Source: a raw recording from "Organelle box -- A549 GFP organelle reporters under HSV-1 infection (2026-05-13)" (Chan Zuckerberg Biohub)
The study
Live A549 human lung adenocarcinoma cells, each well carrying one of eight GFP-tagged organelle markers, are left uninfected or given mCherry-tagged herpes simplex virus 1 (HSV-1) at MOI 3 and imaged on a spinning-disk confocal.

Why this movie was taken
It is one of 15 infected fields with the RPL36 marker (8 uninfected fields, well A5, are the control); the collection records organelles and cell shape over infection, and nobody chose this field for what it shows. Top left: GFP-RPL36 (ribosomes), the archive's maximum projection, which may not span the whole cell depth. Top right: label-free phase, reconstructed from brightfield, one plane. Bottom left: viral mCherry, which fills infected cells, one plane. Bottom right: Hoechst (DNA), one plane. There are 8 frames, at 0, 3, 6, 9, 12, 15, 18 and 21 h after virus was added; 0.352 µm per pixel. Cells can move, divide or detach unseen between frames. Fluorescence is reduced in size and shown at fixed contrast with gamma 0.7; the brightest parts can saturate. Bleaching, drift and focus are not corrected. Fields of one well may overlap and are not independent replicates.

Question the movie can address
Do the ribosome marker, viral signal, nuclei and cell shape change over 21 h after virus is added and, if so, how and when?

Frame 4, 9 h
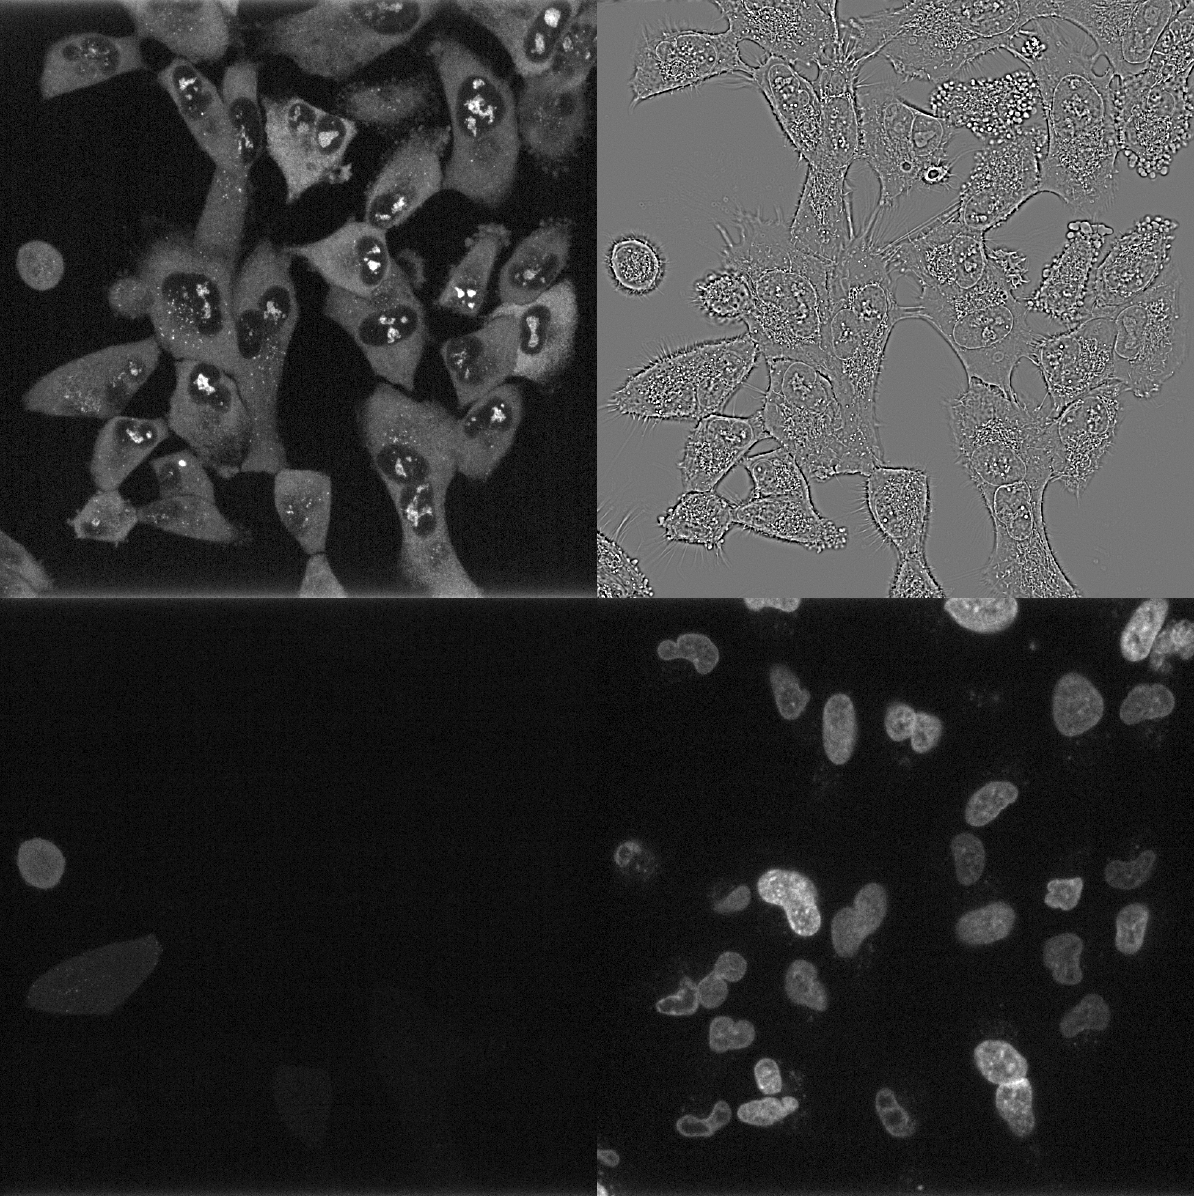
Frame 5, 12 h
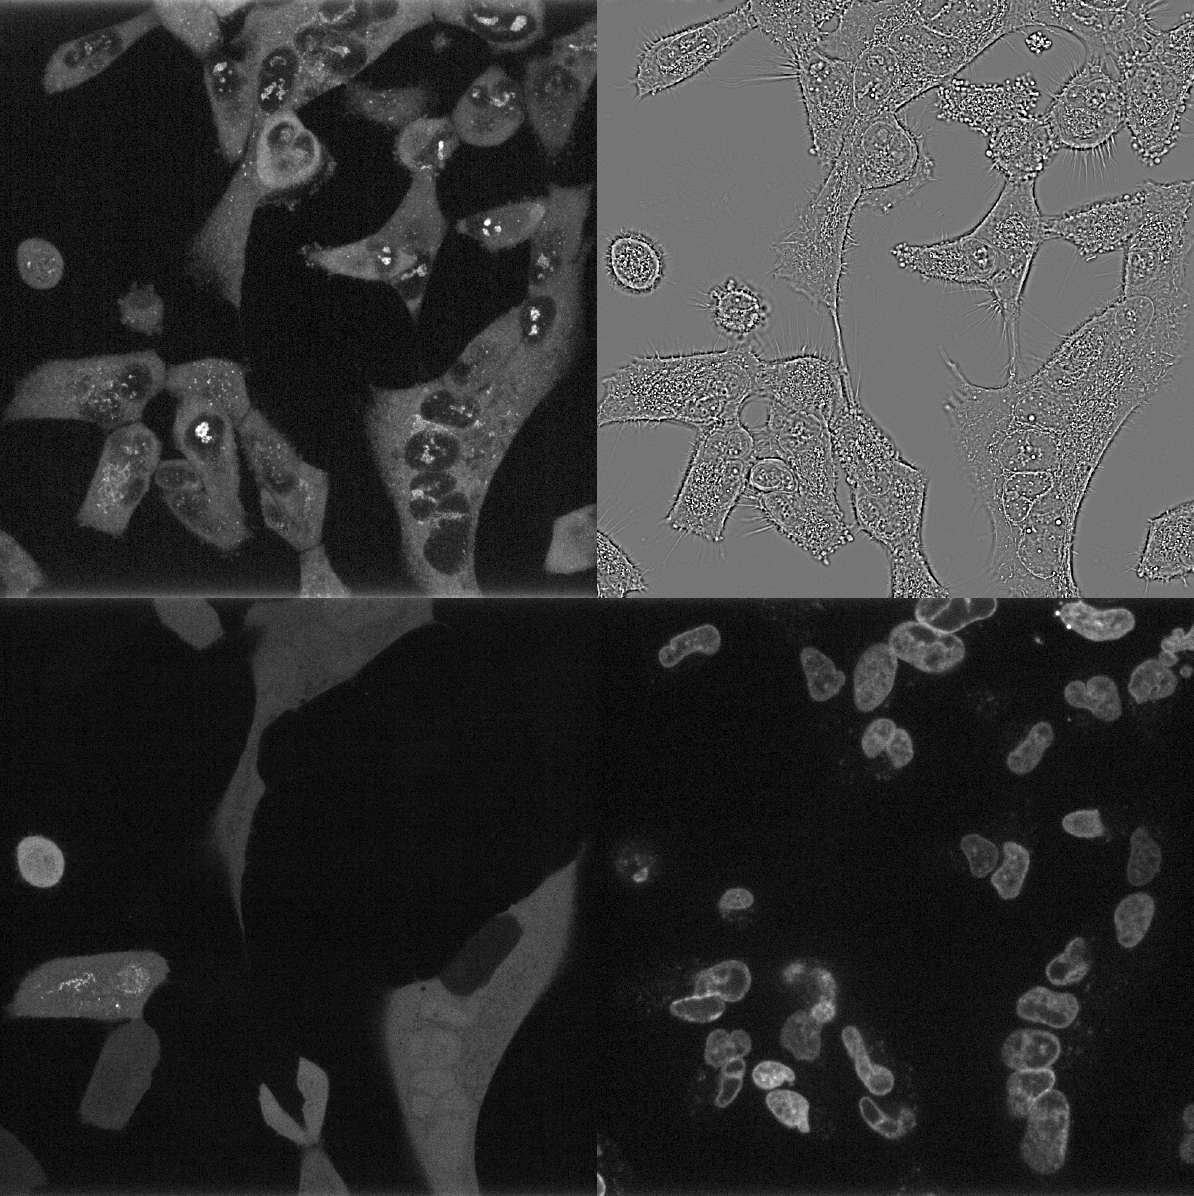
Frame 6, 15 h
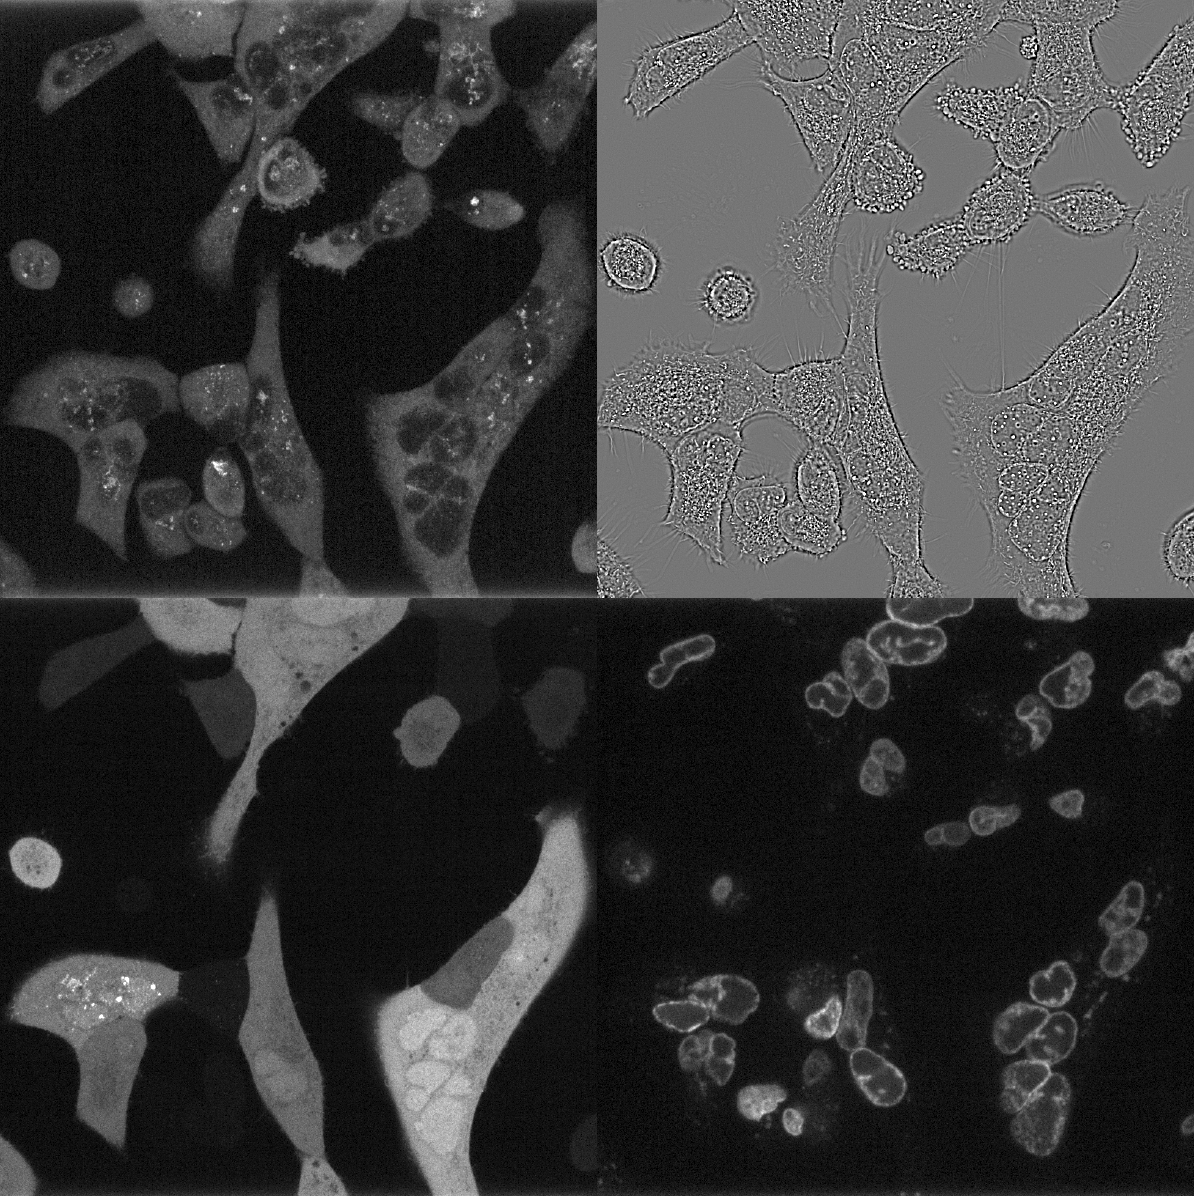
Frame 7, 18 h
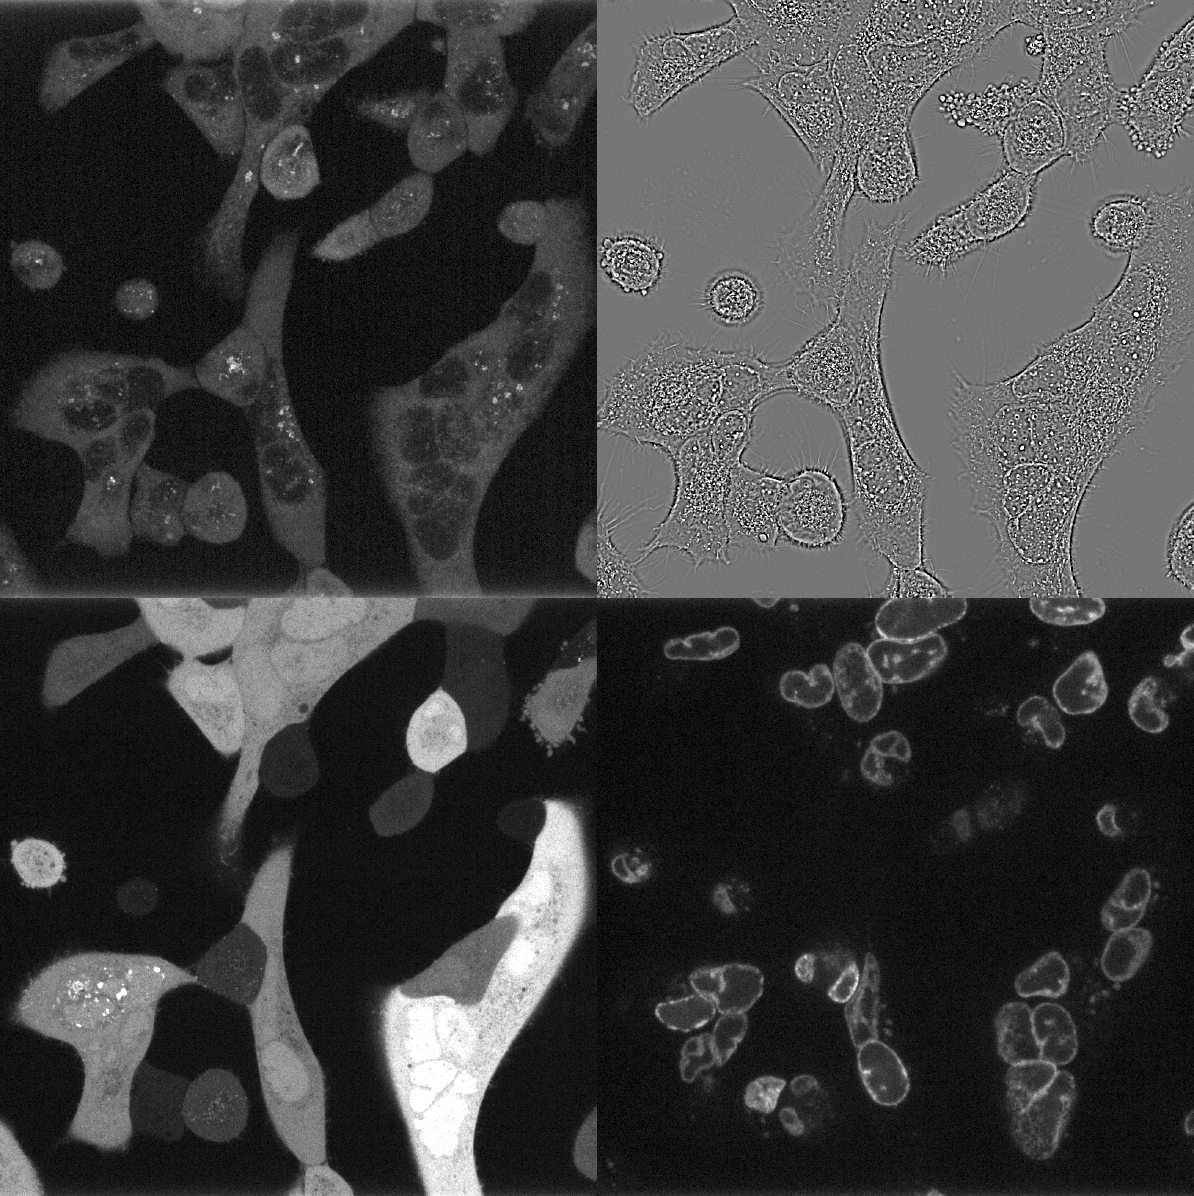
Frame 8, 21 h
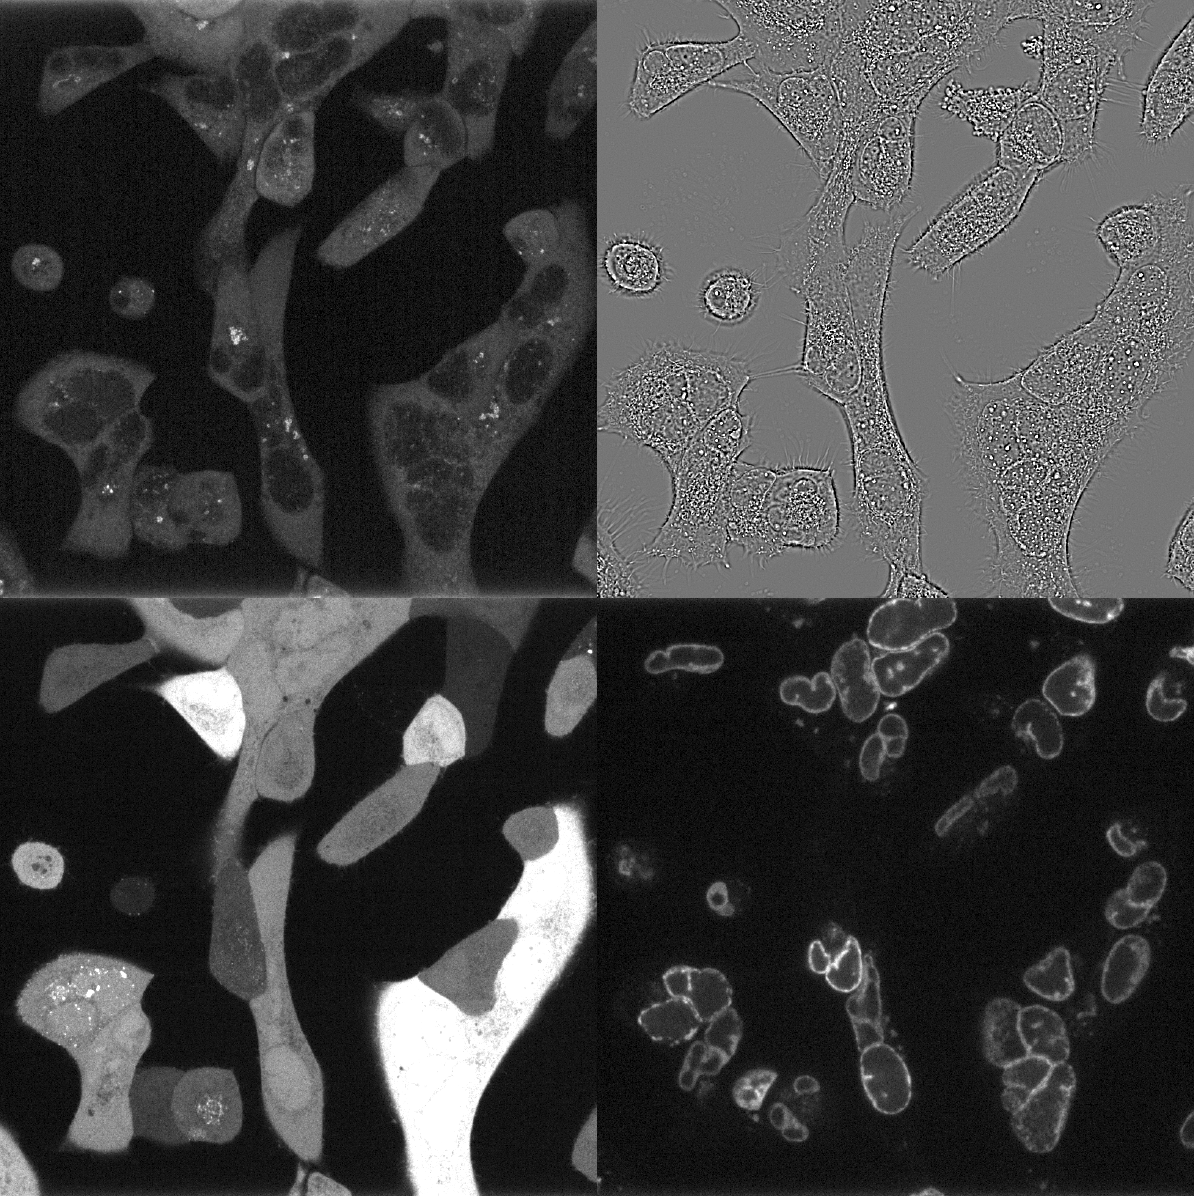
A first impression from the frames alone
One cell's nucleoli unravel into GFP-RPL36 strands before its viral mCherry is detectable. Seen: at 12 and 15 h this rounded cell has nuclear GFP-RPL36 in curved strands instead of compact nucleoli, with mCherry at background although it lies beside a positive sheet. It is faintly positive at 18 h and rises about seven- to eightfold by 21 h behind an intact border, while chromatin rims sharpen. Inference: in this cell nucleolar reorganisation may precede reporter accumulation by up to about 6 h, perhaps driven by incoming virion or immediate-early proteins. In the broad lower-right body at 9 h the order was reversed (faint mCherry, compact nucleoli), so the two events may not be tightly coupled. Rounding stress is a real alternative, and the GFP projection collects more depth than the single mCherry plane.

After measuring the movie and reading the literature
Nucleoli dim before virus reporter in one cell
In one herpes-infected cell the ribosome-making nucleoli became dim and broken up at least one 3-hour frame before the virus's red reporter could be seen, but uninfected cells that round up can look similar for a while, and breakdown of nucleoli by this virus is already well known.

Two needed tests failed or are impossible here. Rounded uninfected nuclei do not look clearly different from the target, and no immediate-early stain or full z-stack exists. The cause is therefore untested.

What is seen is one cell. A two-lobed nucleus lets it be followed from 6 to 21 h. Its peak nuclear GFP-RPL36 falls from 589 at 9 h to 357 at 12 h, and variation within the nucleus drops from 0.69 to 0.38 and stays low. mCherry is indistinguishable from local background at 12 and 15 h, appears at 18 h, and rises about 8.2-fold after linearising by 21 h. The lag is 3-9 h. The shapes at 12-15 h are dim rings and patches more than true strands.

The cell also rounded between 9 and 12 h. Uninfected rounded or recently rounded nuclei in well A5 show equally dim nucleoli (peaks 343-412), and nuclei in that neighbourhood are bright again by 15 h. A maximum projection that misses part of a taller cell could lower the peak in this way, so the projection could have produced part of the effect. The target's chromatin rim at 12-15 h is within the control range. In its favour, the target does not recover. Among target-like negative nuclei linked to the next frame, 27 of 28 stayed so in infected fields and 4 of 9 in controls.

In four infected fields, mCherry-negative nuclei show no nucleolar deficit at 0-6 h but fall below controls at 9 and 12 h, and their rims are stronger. Target-like nuclei are 13 of 35 at 12 h against 3 of 46 in controls, with 9 of the 13 in this field. Leaving out veiled nuclei removes the significance of the nucleolar deficit (15 left at 12 h), though that filter also discards truly dispersed nucleoli. Of 45 linked reporter onsets, loss came before in 16, at onset in 16 and not yet in 13; about 5 of 45 is expected by chance, and about 10 of the 16 are clear by eye. The order is thus loose. All fields come from one well per condition.

My reading, at about 60%, is that this cell was already infected and its reporter lagged, with rounding enhancing the look. The nearest opened paper finds tagged RPL3 and biogenesis factors in nuclear VICE domains by 8 h. UL24 disperses nucleolin, UBF moves at 7 h and B23 after 8-14 h, and reporter onset varies by more than 3 h. What remains is the order against this reporter, which depends on an unidentified construct and its detection limit.

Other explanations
1. Rounding or thickening, with the projection missing or veiling nucleoli, explains the whole 12-15 h appearance and infection came later. About 35%. For: the cell rounds between 9 and 12 h; three uninfected nuclei in A56 look alike, and nuclei in that neighbourhood are bright again at 15 h; no distinctive rim yet. Against: the target does not recover, and target-like nuclei persist more often in infected fields (27/28 vs 4/9). Veiling adds light and cannot by itself lower a maximum-projection peak; a projection that misses depth can.
2. mCherry present but missed in another plane. Under 5%. mCherry elsewhere fills whole cells, Hoechst cuts this nucleus, and both frames are at background.
3. Different cell at 18 h. Under 3%; the two-lobed nucleus persists.
4. Mitosis. Under 3% for the target; no condensed chromosomes are seen and the lobed outline is kept, though 3 h gaps prevent full exclusion.
5. Bleaching. Unlikely alone: from 9 to 12 h cytoplasmic GFP falls less (330 to 274) than the nucleolar peak (589 to 357), and control nucleoli stay bright.
6. Neighbouring positive sheet as source of virus or mCherry. May explain the late start; the border stays sharp and the level differs from the sheet at 18 h. It does not explain the earlier nucleolar change, and cannot be excluded as the source of virus.

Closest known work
Nearest: PMC12204162 (opened in passages): HSV-1 in fibroblasts draws nucleolar ribosome-biogenesis factors and tagged RPL3 into nuclear VICE domains by 8 hpi. Same: a tagged large-subunit ribosomal protein leaves its normal nuclear pattern. Differs: fixed fibroblasts, time of infection rather than order against a reporter.
PMC3019417 (opened): UL24 is necessary and sufficient for nucleolin dispersal and is involved in B23 redistribution; fibrillarin, RNAPI and UBF moves are UL24-independent. Same: nucleolar disruption by HSV-1. Differs: no RPL36, no live order.
PMC2885023 (opened): UBF partly sequestered at 7 h; B23 not markedly affected until after 8-14 h, citing Calle 2008. Same time window; fixed HeLa cells.
PMC5671993 (opened in passages): mCherry reporter onset varies by more than 3 h among cells. Same: asynchronous reporter; differs: Vero cells, no nucleoli.
PMC5676043 and PMC7948757 (passages): live proteomics and live-reporter staging of HSV-1; no matching nucleolar result in passages read. PMC7948757 reports rounding at late infection stages.
PMC10374626 (passages): multiplexed single-cell staging measures nucleoli, and cites nucleolar change as known.
PMC8303250 (passages): review saying HSV-1 modifies nucleoli while replication compartments form. Belin 2009 is cited there; I did not find it in the searches or read it.
Left as new: only the frame order of RPL36 loss against this reporter in living A549 cells.

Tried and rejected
Cell swap and off-plane mCherry: rejected for the target. One-cell uniqueness: rejected; similar mCherry-negative nuclei occur in other infected fields. Uninfected rounded cells as a negative control: not clean, they resemble the target. Filtering on low nucleoplasm/cytoplasm GFP: inconclusive because it also selects on the outcome. Early chromatin rim as a sign of infection in the target: not supported at 12-15 h. Automatic segmentation includes some off-nucleus or debris objects, and links were checked by eye in montages only, so track counts are approximate; persistence in controls rests on 9 links. The rim comparison in a check crashed and was rerun in a check. One late search was refused because the limit was reached.

